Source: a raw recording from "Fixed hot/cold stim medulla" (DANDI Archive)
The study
The authors image live larval zebrafish by two-photon microscopy while the water flowing past them is warmed and cooled, to ask how neurons of the medulla represent hot and cold stimuli.

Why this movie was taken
It is one of many optical planes recorded one after another, each during its own run of the same sequence of about 18 min. This is plane index 16 of fish 94 (5 days post fertilisation, nac -/-; Elavl3-H2B:GCaMP6s), aimed at the medulla; neighbouring regions may be included. The single grey panel shows H2B:GCaMP6s, a calcium indicator in neuronal nuclei: each small spot is a nucleus, brighter when its neuron is active. The clip runs 0-1068 s in 171 frames, each a 6.3 s average, so fast events are blurred. Pixels are 0.893 µm. Approximate water temperature: 24.6 °C until 31 s; 19.2 by 82 s; 24.6 by 107 s; 29.9 by 165 s; 28.4 by 198 s; 32.5 by 218 s; 31.2 by 325 s; 18.6 by 422 s; 24.8 from 548 s; 31.6 by 666 s; 25.5 by 810 s; 18.8 by 926 s; 28.0 by 1012 s; 25.1 by 1053 s; 27.9 at the end. Contrast is fixed; motion and bleaching are uncorrected; orientation may be rotated or mirrored.

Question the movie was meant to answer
Does nuclear calcium signal in this plane change with water temperature, and if so in which cells and when?

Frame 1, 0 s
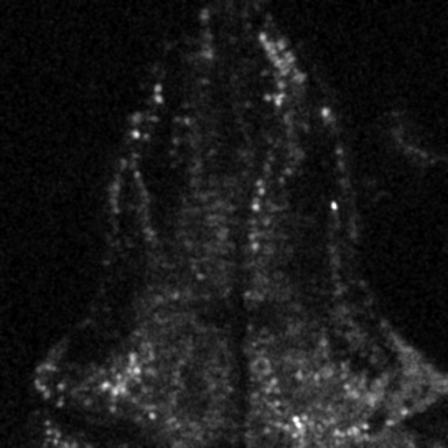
This plane cuts through the hindbrain of a larval zebrafish, where neurons on either side of the midline help turn sensory input into swimming commands. In other larval zebrafish work, trigeminal sensory neurons detect heat and send axons into the hindbrain, where circuits separate warming from cooling and combine temperature level with its rate of change; reticulospinal neurons carry motor commands to the spinal cord. Much deeper cooling than here, to 11 °C, made hindbrain calcium surge within about half a minute (PMC8996001). The coming temperature swings test which cells here follow heat, cold or the change itself, and whether they respond again when a stimulus returns. Nuclear calcium rises and falls slowly, so this reporter tracks sustained activity better than single spikes.

At 24.6 °C, before the first cooling, most nuclei are dim. Brighter ones lie in lateral clusters and longitudinal columns along the narrow part, probably the caudal medulla, and in patches across the broad part, probably more rostral hindbrain. The dark stretches between columns are probably neuropil, which holds few nuclei. A ring of nuclei about 16 µm across, beside the midline, may surround a large cell, possibly reticulospinal, whose cytoplasm a nuclear reporter leaves dark. One lateral cluster has no equally bright partner across the midline, which could reflect tilt of the fish, uneven expression or real activity. A single frame cannot separate baseline fluorescence from firing, so this is only the reference state.

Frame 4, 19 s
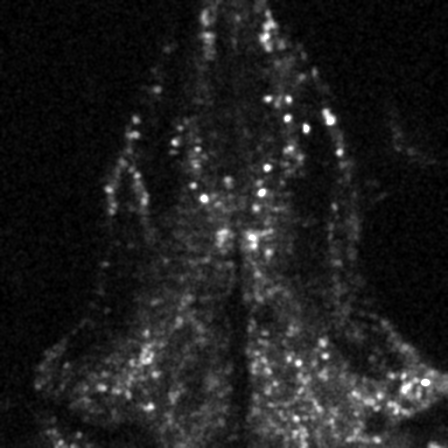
Much of this change probably comes from a slow shift in depth, with different hindbrain cells entering the optical plane. Water is still at 24.6 °C, so none of it is a temperature response. The large lateral cluster in the narrow caudal part largely vanishes within 6 s, the possible large-neuron ring is lost, and the midline cleft reaches further caudally. Activity alone would not easily remodel anatomy this way.

Meanwhile, scattered nuclei in the medial and lateral columns brighten steadily from 6 to 19 s, and a pair of groups flanking the midline emerges together. These could be newly focused cells, or neurons firing spontaneously or around a swim attempt; light from the scanning laser can also drive activity in larvae. The movie cannot yet separate these.

The 0 s view is therefore a poor reference, and its one-sided cluster was probably strongly plane-dependent. A steadier baseline is needed before cooling starts at about 31 s.

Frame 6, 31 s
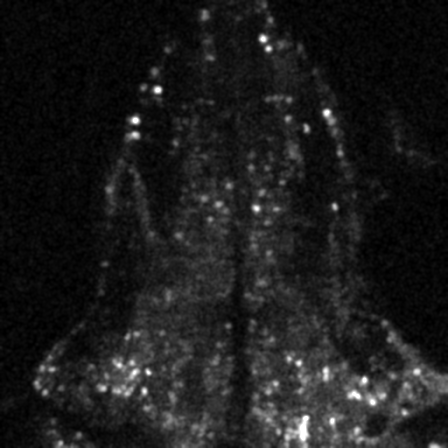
Different hindbrain cells are still passing through the optical plane, so the baseline has not settled as cooling is about to start. The water has stayed at 24.6 °C, which rules out a thermal response. The paired groups beside the midline dim together by 25 s and are lost by 31 s, while the cleft between the two halves extends further caudally and nuclei in the broad rostral part are replaced by others. Calcium clearing after a shared burst could explain the paired fading, but not the altered anatomy, so a depth shift probably explains most of it.

Some nuclei can be followed in place. Several in the medullary columns dim, whereas a few in the lateral chain on one side brighten stepwise. That opposite trend could be real firing, but a tilted fish drifting in depth would also produce it. Cold-responsive cells will need to change while their neighbours stay recognisable.

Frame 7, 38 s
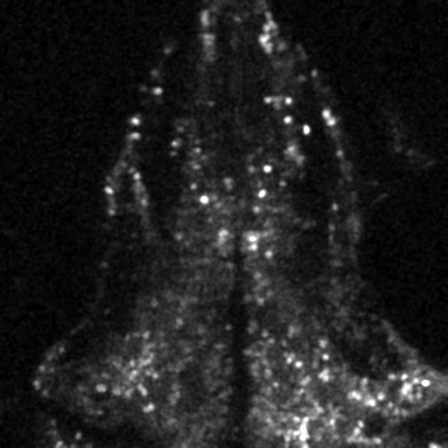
In the first seconds of cooling the hindbrain mostly returns to the pattern it showed at 19 to 25 s, so this is not yet a cold response. The water has probably cooled by less than 1 °C, and overall nuclear calcium signal is only just above its 19 s level, when the water was still at 24.6 °C. A response this early would favour cells sensitive to the start or rate of cooling rather than to cold itself.

The paired groups flanking the midline brighten together again, and so do nuclei in the caudal and medial columns. Most of these cells were also bright before cooling, so shared spontaneous or swim-related firing fits as well as temperature does. The 31 s view now looks like the exception, probably a brief movement or depth excursion from which the tissue has come back, because much of the rostral pattern returns as well.

Some nuclei near the lateral chains dim, so the change is not a uniform gain in brightness. Only persistence through cooling, and recurrence at later coolings, would link any of these cells to temperature.

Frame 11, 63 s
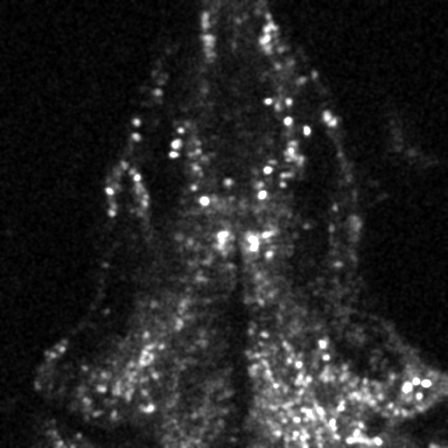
Medullary neurons on both sides brighten as the water falls to roughly 21 °C, the first broad sign of a cooling response. Overall signal is about a quarter higher than at 38 s, and two to three times as many nuclei brighten clearly as dim. The paired groups beside the midline, the forked lateral chain and a one-sided group of two or three nuclei at the outer edge of the medial column all take part. Slow nuclear calcium would integrate sustained firing in this way. The cells could encode falling temperature or the cold level reached, and slower calcium removal in the cold could add to the rise.

None of these groups is yet specific to cooling. The one-sided and paired groups were also bright at 19 s, before cooling began, and the paired groups dip at about 50 to 57 s before recovering. From 44 s onward the same nuclei stay recognisable while their brightness goes up and down together, so fluctuating activity, perhaps around swim attempts, explains the dip better than two alternating depths.

A minority of medullary nuclei dim, so cooling does not excite the region uniformly.

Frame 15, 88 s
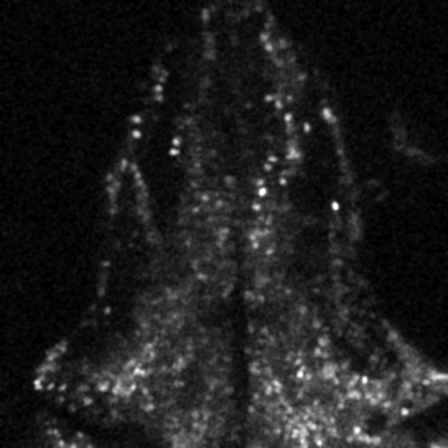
Cooling recruits medullary neurons broadly, and the signal starts to fall around the turn toward warming. From 63 to 75 s the same nuclei stay recognisable, making this the most reliable stretch so far, and overall signal climbs to its highest level, more than a third above that at 38 s, as the water nears 20 °C. The paired midline groups, the one-sided group and both lateral chains are bright together. Cold-driven or cooling-driven firing would do this, and slower calcium removal in the cold could add to it.

Signal slips by about a tenth by 82 s, at the 19.2 °C minimum, so the response may already be adapting. By 88 s, at about 20.5 °C, a third of the peak is gone. Most nuclei dim nearly in place, with less than half a micrometre of sliding, so falling calcium probably contributes. Rostral nuclei are being replaced at the same time, so a depth change probably adds to the loss, and neither cause can be excluded for a single cell.

One nucleus in the opposite lateral chain does the reverse. It brightens at 82 s and stands out by 88 s, as a late cold response, a response to the turn toward warming or a cell entering focus would.

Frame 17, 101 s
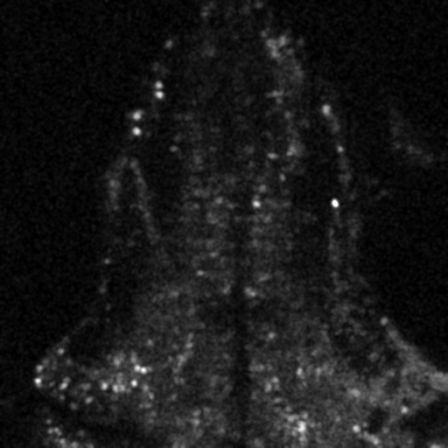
The signal recruited by cooling collapses as the water rewarms from roughly 20 to 23 °C. Overall brightness falls by another quarter between 88 and 101 s, to below its starting level; well over half of the nuclei dim clearly and fewer than one in ten brighten. The paired midline groups and the one-sided group at the outer edge of the medial column fade stepwise and are almost gone by 101 s. Having built up during cooling, they behave as cold-responsive neurons would once drive ends, and nuclear GCaMP6s could plausibly clear this fast.

Depth drift probably exaggerates the loss. The tissue slides about 2 µm caudally, and the broad rostral hindbrain loses many bright nuclei, especially on the side opposite the one-sided group.

A few cells resist. On the one-sided group's own side, four lateral-chain nuclei stay bright and two of them brighten, perhaps through warming-related firing or better focus. The bright nucleus in the opposite chain also persists through rewarming, so it does not simply follow cold; sustained activity, slow calcium clearance or a high reporter level could hold it up.

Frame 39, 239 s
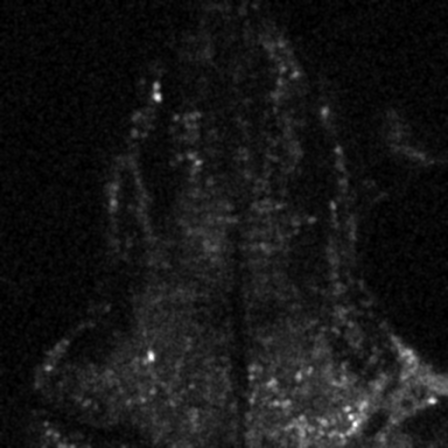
Heating brightens a few neurons at the rostral edge of the hindbrain while much of the medulla stays quiet. The water held near 24.8 °C to about 139 s, with most landmarks recognisable. As it then warms toward 30 °C, two nuclei at the rostral margin, on the side of the bright lateral-chain nucleus, brighten about threefold by 176 s. They dip during the brief slip to about 28.5 °C, return at 201 s and ease by 239 s in steadier heat. Warm-driven neurons that adapt would do this. A rostral group on the same side also brightens and stays bright.

Other cells lose signal. A nucleus beside the midline on the margin's side, bright at 138 s, is dim by 163 s, as a heat-suppressed neuron would be. The four opposite lateral-chain nuclei fade by 170 s, and the bright chain nucleus goes too. Two nuclei just outside the medial column appear only around 188 s, during the brief cooling, and fade by 214 s.

Tissue movement remains a strong rival. The hindbrain slides almost 4 µm caudally with the first warming, returns by 195 s and slides again with the second. A rostral nucleus visible at 195 and 239 s, but not at 214 s, probably moves in and out of the plane in this way.

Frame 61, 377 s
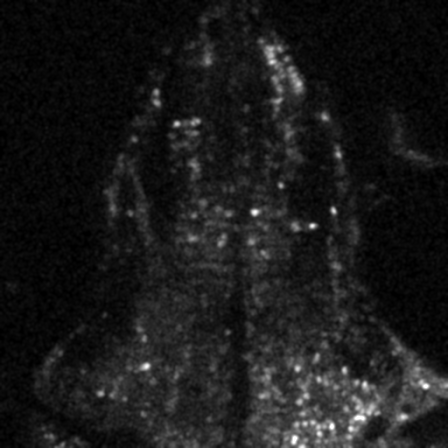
Cooling again coincides with brightening medullary neurons, now including candidates on both sides. During the hot hold to 308 s most cells change little. By 333 s, just after cooling begins, a transverse row in the medial column brightens, as do two nuclei outside the opposite column. Both sets were already faintly visible and climb to 352 s, then stay bright at 377 s, near 24 °C. The water is not yet cold, so they probably follow falling temperature or release from heat. The row lies near the first-cooling group, but the same cells cannot be confirmed.

The caudal lateral cluster on the opposite side flares between 352 and 377 s, along with a nucleus beside the midline. The flare could be recruitment by further cooling, but slight rostral sliding of tissue leaves depth change possible. The chain pair fades, so cells do not all brighten together.

The rostral group I called possibly warm-responsive grows brighter and denser during cooling, which weakens that reading.

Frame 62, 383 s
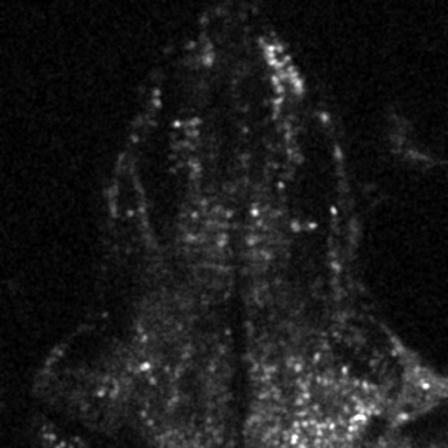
Most medullary neurons hold their nuclear calcium level as the water cools through roughly 24 °C, just below its starting temperature. The caudal lateral cluster stays bright after its flare, so it outlasts a single 6 s average, as sustained firing or slow nuclear calcium clearance would allow.

The transverse row no longer behaves as one unit. Its outer nucleus stays bright while the nuclei at its inner end dim in place. The inner cells may have responded to the onset of cooling and begun to adapt, while the outer cell keeps firing or clears calcium more slowly. The nucleus beside the midline and the outer of the two nuclei beyond the opposite column also soften slightly, but one step is too little to call a decline.

Landmarks barely move sideways, yet small changes in the cluster's outline and the rostral texture leave a slight depth shift possible. The coldest water, near 422 s, will show which cells track cold itself.

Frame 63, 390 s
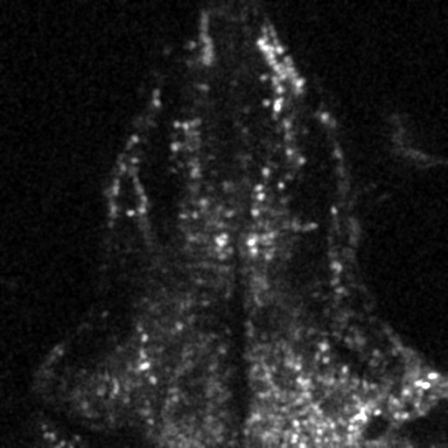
Cooling through roughly 23 °C coincides with the start of a broad rise in medullary calcium. Overall signal climbs by about 30% within one 6 s step; about half of the nuclei brighten clearly and no more than a tenth dim. The paired groups flanking the midline brighten together, along with the caudal lateral cluster and a short file of medial-column nuclei beside the midline on the cluster's side. The paired groups also brightened broadly with other cells as the first cooling deepened, so recruitment by cooling now has a repeat.

The tissue moves too. Rostral nuclei are exchanged, several bright ones appear at one rostral lateral edge, and this view differs from the previous one more than most neighbouring frames do. A swim attempt could link movement and bilateral firing, but no behaviour is recorded here. A change of depth alone should hide about as many cells as it reveals, unless the new level is brighter, so it probably explains only part of the rise.

The two candidates outside the medial column dim and blur, so their loss cannot be read simply as adaptation. In the transverse row the outer nucleus dims while a neighbour brightens, which weakens my 383 s idea of inner cells adapting while the outer one sustains.

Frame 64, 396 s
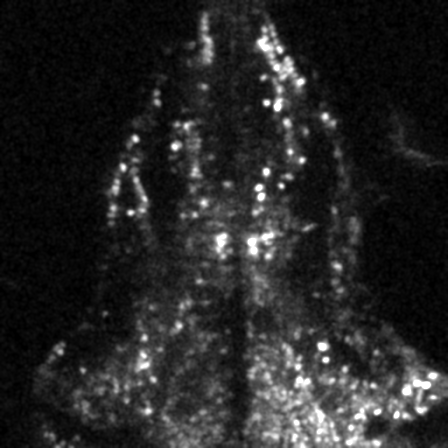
Neurons across the medulla are now strongly recruited as the water cools to about 22 °C. Overall signal rises by almost another 30% in 6 s, and more than half of the nuclei brighten clearly while fewer than one in ten dim. The caudal lateral cluster, the medial-column file, both lateral chains and much of the rostral hindbrain on the cluster's side all gain, and the paired midline groups reach the top of the display range on both sides. Refocusing would mainly redistribute light and make fine detail crisper, but fine detail rises only in step with overall brightness, so settling after movement does not explain the gain.

Calcium building up in many neurons at once fits better. Cold-driven activity, a threshold crossed during cooling or a bilateral burst around a swim attempt could each produce it. Cold itself may also raise calcium: in larvae cooled much further, to 11 °C, hindbrain calcium surged and stayed high until rewarming (PMC8996001). A broad rise therefore need not mean that every cell encodes temperature.

Depth change still contributes, because rostral lateral nuclei are being exchanged and the tissue has begun sliding back caudally. Two neighbouring rostral nuclei brighten in place, through firing or focus.

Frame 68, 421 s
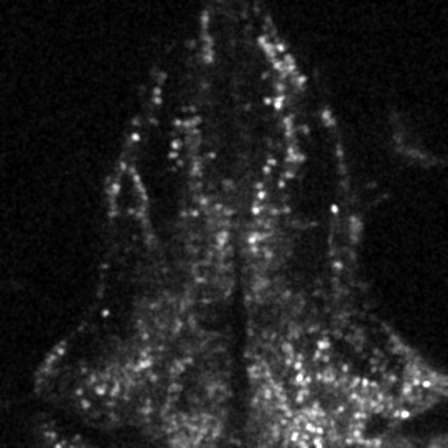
The broad calcium rise peaks before the coldest water and then relaxes, so it does not simply report how cold the water is. Overall signal stays on a plateau from 396 to 408 s, as the water cools through about 21 °C, at more than twice its level during the hot hold. It then falls by about a fifth by 421 s, near the 18.6 °C minimum. The neurons may respond to cooling itself, adapt, or be slowed by deepening cold.

The paired groups flanking the midline and the caudal lateral cluster dim in this fall, but both stay visible. The bright rostral lateral nuclei disappear with them and the rostral texture is replaced, so a slow depth shift probably contributes, and the cluster's loss is not clearly adaptation.

Two nuclei go against this trend. One at the rostral lateral margin, on the transverse row's side, climbs steadily from 396 s. Another, in the lateral chain on the cluster's side, emerges by 415 s and is bright at 421 s. It lies within about 2 µm of the nucleus that brightened around the first cold minimum, so it is probably the same neuron responding again, although focus remains a rival.

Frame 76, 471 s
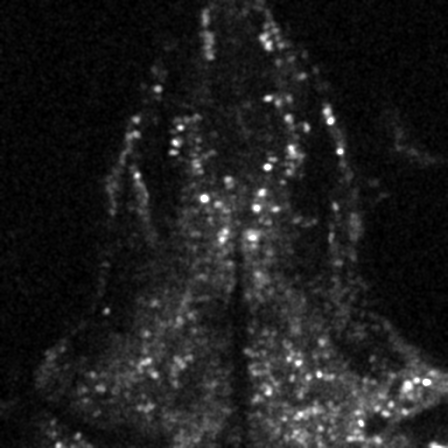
With the water held near 18.5 °C, medullary neurons separate into those that adapt and those that stay active. Overall signal sags by about a tenth from 421 to 471 s yet remains roughly 1.5 times its level in heat. The caudal lateral cluster falls almost back to its level before cooling, and the lateral-chain nucleus that stood out at 421 s fades. Because temperature is nearly constant, these losses fit adaptation or drift out of focus, not the end of cold.

Other cells build up instead. Two or three nuclei further caudally in that chain brighten between about 427 and 471 s, as does one medial nucleus on each side, and they remain bright. The paired midline groups also recover from a dip near 427 s and stay bright. These behave like delayed, sustained responses to cold level; no rewarming is available to drive them. The nucleus at the rostral lateral margin fluctuates but is still visible.

Slow depth drift probably still contributes. The opposite chain's forked outline opens at its rostral end and many rostral nuclei disappear, although sliding within the plane is less than 1 µm. The paired groups stay bright despite this rostral loss, so the two are not always linked.

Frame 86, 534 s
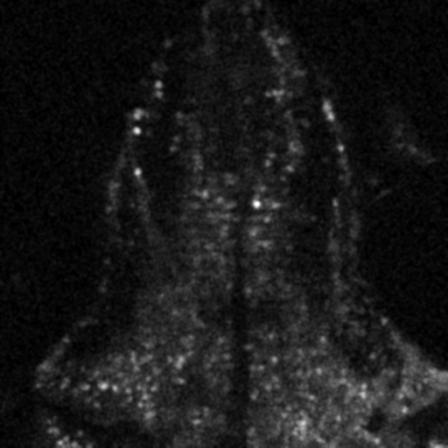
Rewarming coincides with the shutdown of medullary neurons that had stayed active in the cold. From 471 s to about 499 s the water remains near 18.4 °C, and most nuclei, including the late-rising chain and medial cells, hold steady calcium, as a sustained response to cold would. Once warming begins, overall signal falls by about a quarter between 503 and 534 s, when the water reaches about 23 °C. The paired midline groups weaken first, by 515 to 528 s, and much of both medial columns then goes dark. The first cooling ended in the same way, so calcium clearing after a cold-dependent drive ends is a good explanation.

A movement sharpens the loss. The tissue slides about 2 µm caudally between 515 and 534 s, rostral nuclei are replaced, and the cleft extends caudally. The abrupt last step therefore probably includes a change of depth.

Not every cold-active cell goes dark together. The medial nucleus on the cluster's side stays bright while its opposite partner fades, and the opposite lateral chain keeps bright nuclei as the cluster-side chain dims. Different clearance or tuning could explain this, but tilt would also produce such an exchange.

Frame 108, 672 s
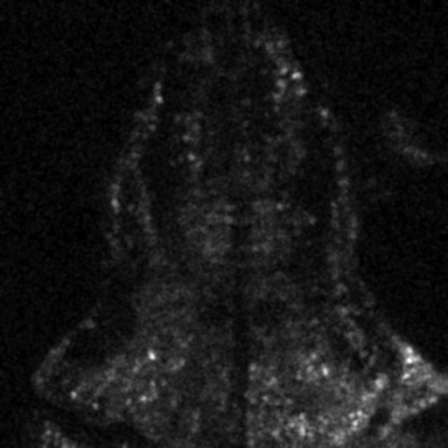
A bilateral row of medullary nuclei fades before as well as during heating, so heat alone does not explain its loss. The row crosses the midline and includes the bright medial nucleus on the cluster's side. It strengthens by 559 to 565 s, as the water settles near 24.9 °C, then weakens from about 578 s although the temperature stays there until 630 s. Calcium clearing after the cold, adaptation or slow drift could cause this first decline. The medial nucleus falls further as the water is heated to 31.6 °C, and it was also dim in the earlier heat, so suppression by warmth may add to it.

Two nuclei at the cluster-side rostral margin do the opposite. They begin to brighten at 635 s, as heating starts, and are about two and a half times brighter by 672 s. They also brightened in the first heating, which makes them the best heat-responsive candidates here. The tissue slid about 2 µm caudally around 653 s, however, and lateral-chain outlines and rostral cells change.

A few nuclei of the caudal lateral cluster brighten slightly from about 641 s, far less than the whole cluster did during cooling. An elongated source at the extreme rostral edge flares between 559 and 603 s, then disappears before heating; its shape suggests non-nuclear tissue passing through the plane.

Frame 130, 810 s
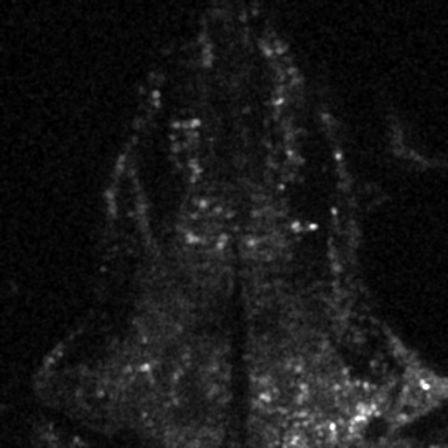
A pair of medullary nuclei again brightens as heat is withdrawn, but its rise starts before cooling does. The two nuclei just outside the medial column, on the caudal cluster's side, emerge between about 691 and 716 s while the water is still held near 31.5 °C. They climb faster once it cools from about 738 s, and peak near 804 s at about 26 °C, close to the temperature of their 364 s peak. Slow recovery within heat, falling temperature or release from heat could each contribute. The pair was dim during the 24.9 °C hold and while warming through 26 °C, so it does not simply prefer intermediate temperatures. The opposite transverse row strengthens too, mainly from 716 to 766 s.

The midline-crossing row lost during heating has not re-formed: its bright medial nucleus is still dim at 810 s. A different transverse row, about 30 µm further rostral at the level of the paired groups, appears from about 766 s. Overall signal stays near its hot level, so cooling to 25.5 °C recruits few cells.

Movement remains a rival. The tissue slides nearly 3 µm rostrally, as it did when the pair last brightened, rostral nuclei are exchanged, and a lateral-chain nucleus appears abruptly near 766 s.

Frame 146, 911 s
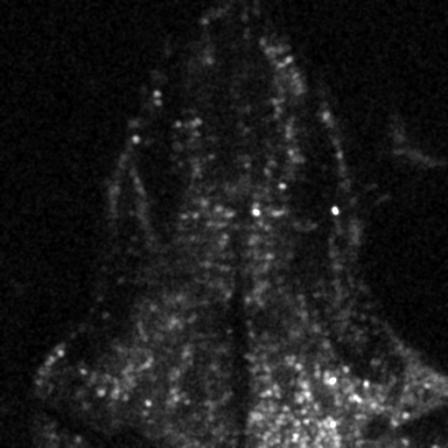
A third broad recruitment begins as mild cooling becomes cold. Overall signal stays near its hot level while the water drifts down to about 24 °C, then rises by more than a third between 861 and 911 s, when it reaches about 20 °C. Rostral nuclei become dense and bright, the caudal lateral cluster recovers, and the row crossing the midline returns while the more rostral row fades. The same kind of rise came with both earlier coolings. Altered rostral texture shows that a change of depth also contributes.

On the pair's side, the nucleus beside the midline strengthens steadily from about 816 s and one in the lateral chain from about 867 s; both are bright by 904 to 911 s. The chain nucleus lies within about 2 µm of the cell that stood out around both earlier cold minima, so it is probably one neuron responding a third time.

The pair outside the medial column does the opposite. It dims gradually after its peak near 804 s and is almost gone by 892 s, at about 22 °C, as also happened when the previous cooling became cold. It stays dim although the tissue again lies about 2 µm rostral, so position alone does not set its brightness. Release from heat, followed by adaptation or suppression in the cold, would fit.

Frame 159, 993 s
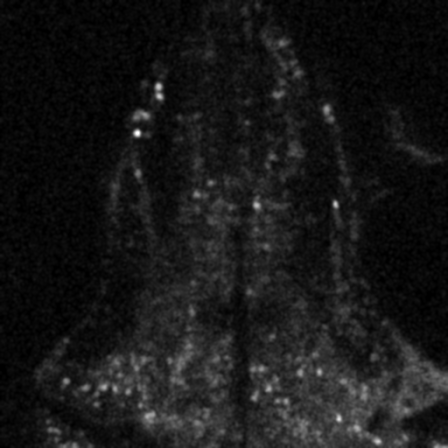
Medullary neurons keep most of their cold signal while the water is held near 18.5 °C, then lose it quickly in rewarming. Overall signal peaks at about 924 s and sags only a tenth by 980 s. It then falls by almost a fifth by 993 s, as the water passes about 22 °C.

Within the hold, cells diverge much as they did in the previous one. The caudal lateral cluster fades by about 968 s. A nucleus in the opposite forked chain brightens strongly between about 917 and 949 s, caudal nuclei in the cluster-side chain brighten from about 955 s, and a medial nucleus opposite the cluster and the paired midline groups strengthen to 980 s. Temperature barely changes until 973 s, so these gains fit delayed, sustained responses to cold, not responses to warming, and their recurrence strengthens that reading.

The two earlier cold candidates, beside the midline and in the lateral chain, stay bright to about 967 s. They dim slightly by 980 s, at only about 19 °C, and further by 993 s. The final loss coincides with the fastest warming, as cold-driven cells predict, but the tissue also slides nearly 2 µm caudally and rostral cells are exchanged. Depth change therefore probably shares in it, as at the end of the previous cold period.

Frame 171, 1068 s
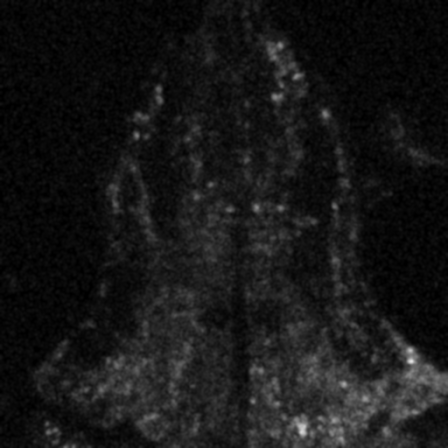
Away from the cold, the medulla returns to low activity, and small temperature swings produce weaker, partly reversible changes. Overall signal is lowest near 1024 s, with the water at about 28 °C, and partly recovers by 1049 s as it cools toward 25 °C. The nucleus beside the midline on the cluster's side follows the same course, dim at 1030 s, brighter by 1055 s and dimmer again at 1068 s, as a cell suppressed by warmth would. The rest of its midline-crossing row stays visible throughout.

On the side opposite the caudal cluster, lateral-chain nuclei dim by 1018 to 1030 s, partly return near 25 °C, then fade on rewarming. Nuclei at the cluster-side rostral margin largely do the reverse, brightening by 1030 s and again at 1068 s, as they did in both earlier heatings. A brief rise at 1049 s, near the coolest point, breaks the pattern. They remain the best heat candidates, though the tissue slid about 3 µm caudally by 1005 s and came back during these changes. Two medial nuclei opposite the cluster flare only at 1005 s, perhaps a brief burst.

Across the recording, broad recruitment came with each of three coolings below about 23 °C and ended in each rewarming, while heat drove few cells. Depth shifts leave individual candidates less certain than this population pattern.

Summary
This hindbrain plane, mainly medulla, contains neurons that could turn thermal input into swimming commands; H2B:GCaMP6s reports their sustained activity slowly. Cooling is the main driver here. Overall signal rose to about 2.3, 2.2 and 1.5 times its level in heat during the three coolings (peaks at 75, 402-408 and 924 s), and fell in each rewarming (82-101, 503-534 and 980-993 s). About 70%, 70% and 40% of the brighter nuclei stood clearly above their usual level. The rise peaked before or near the coldest water and partly adapted. During cold holds near 18.5 °C the caudal lateral cluster faded, while caudal chain and medial nuclei built up late (427-471 and 917-980 s).

Smaller groups behaved differently. A nuclear pair outside the medial column brightened as heat was withdrawn (peaks at 364 and about 804 s) and vanished in the cold. Two rostral-margin nuclei brightened in heating (163-207, 666-691 and 1018-1030 s). Depth shifts repeatedly exchanged cells, especially at 31, 390, 534 and 993 s.

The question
Yes for the population, less surely for single cells. Nuclear signal rises across both sides whenever the water cools below about 23 °C. The best cold candidates are the paired midline groups, the caudal lateral cluster, and a lateral-chain nucleus seen at the same place in all three cold periods (82-106, 421-439 and 880-980 s). The pair outside the medial column suggests release from heat, since it was dim at a steady 24.9 °C. The rostral margin is the heat candidate.

Depth drift is not the whole explanation. A nearby plane of this fish, recorded in a separate run, shows recognisable cells brightening in place at the same three coolings, and planes from two other larvae rise then too. A more distant plane of this fish shows weaker cold and stronger heat responses, so the effect is not a uniform optical one. The rise need not be temperature coding by every cell: cooling larvae to 11 °C produced a general hindbrain calcium surge (PMC8996001), and slower calcium removal could add. Signal was also raised at 19 s, before any cooling.

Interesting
1. The hindbrain slides 2-3 µm rostrally in cooling from heat (377 and 792 s) and 2-4 µm caudally in warming (101, 157, 534 and 1005 s), then creeps back when temperature holds. Other planes of this fish repeat it. Similar drift in cooled larvae was attributed to stage expansion and changes in the larva's shape (PMC8996001). It could mimic tuned cells. Confidence in the pattern is high, in the cause low. Test with volumetric imaging of a calcium-insensitive nuclear marker, with and without paralysis.

2. The response adapts differently between cells in constant cold: the caudal cluster peaks early and fades, while chain and medial nuclei rise late and last until rewarming. They may encode cooling and cold level separately. Confidence is moderate, because the order repeats in two cold holds. Test with steps and ramps to the same cold temperature, registered in three dimensions.

3. The broad rise could be thermosensory drive or a direct effect of cold on calcium handling and the indicator. Confidence in either is low. Test by silencing or ablating trigeminal neurons, and by repeating the coolings with neural activity blocked.

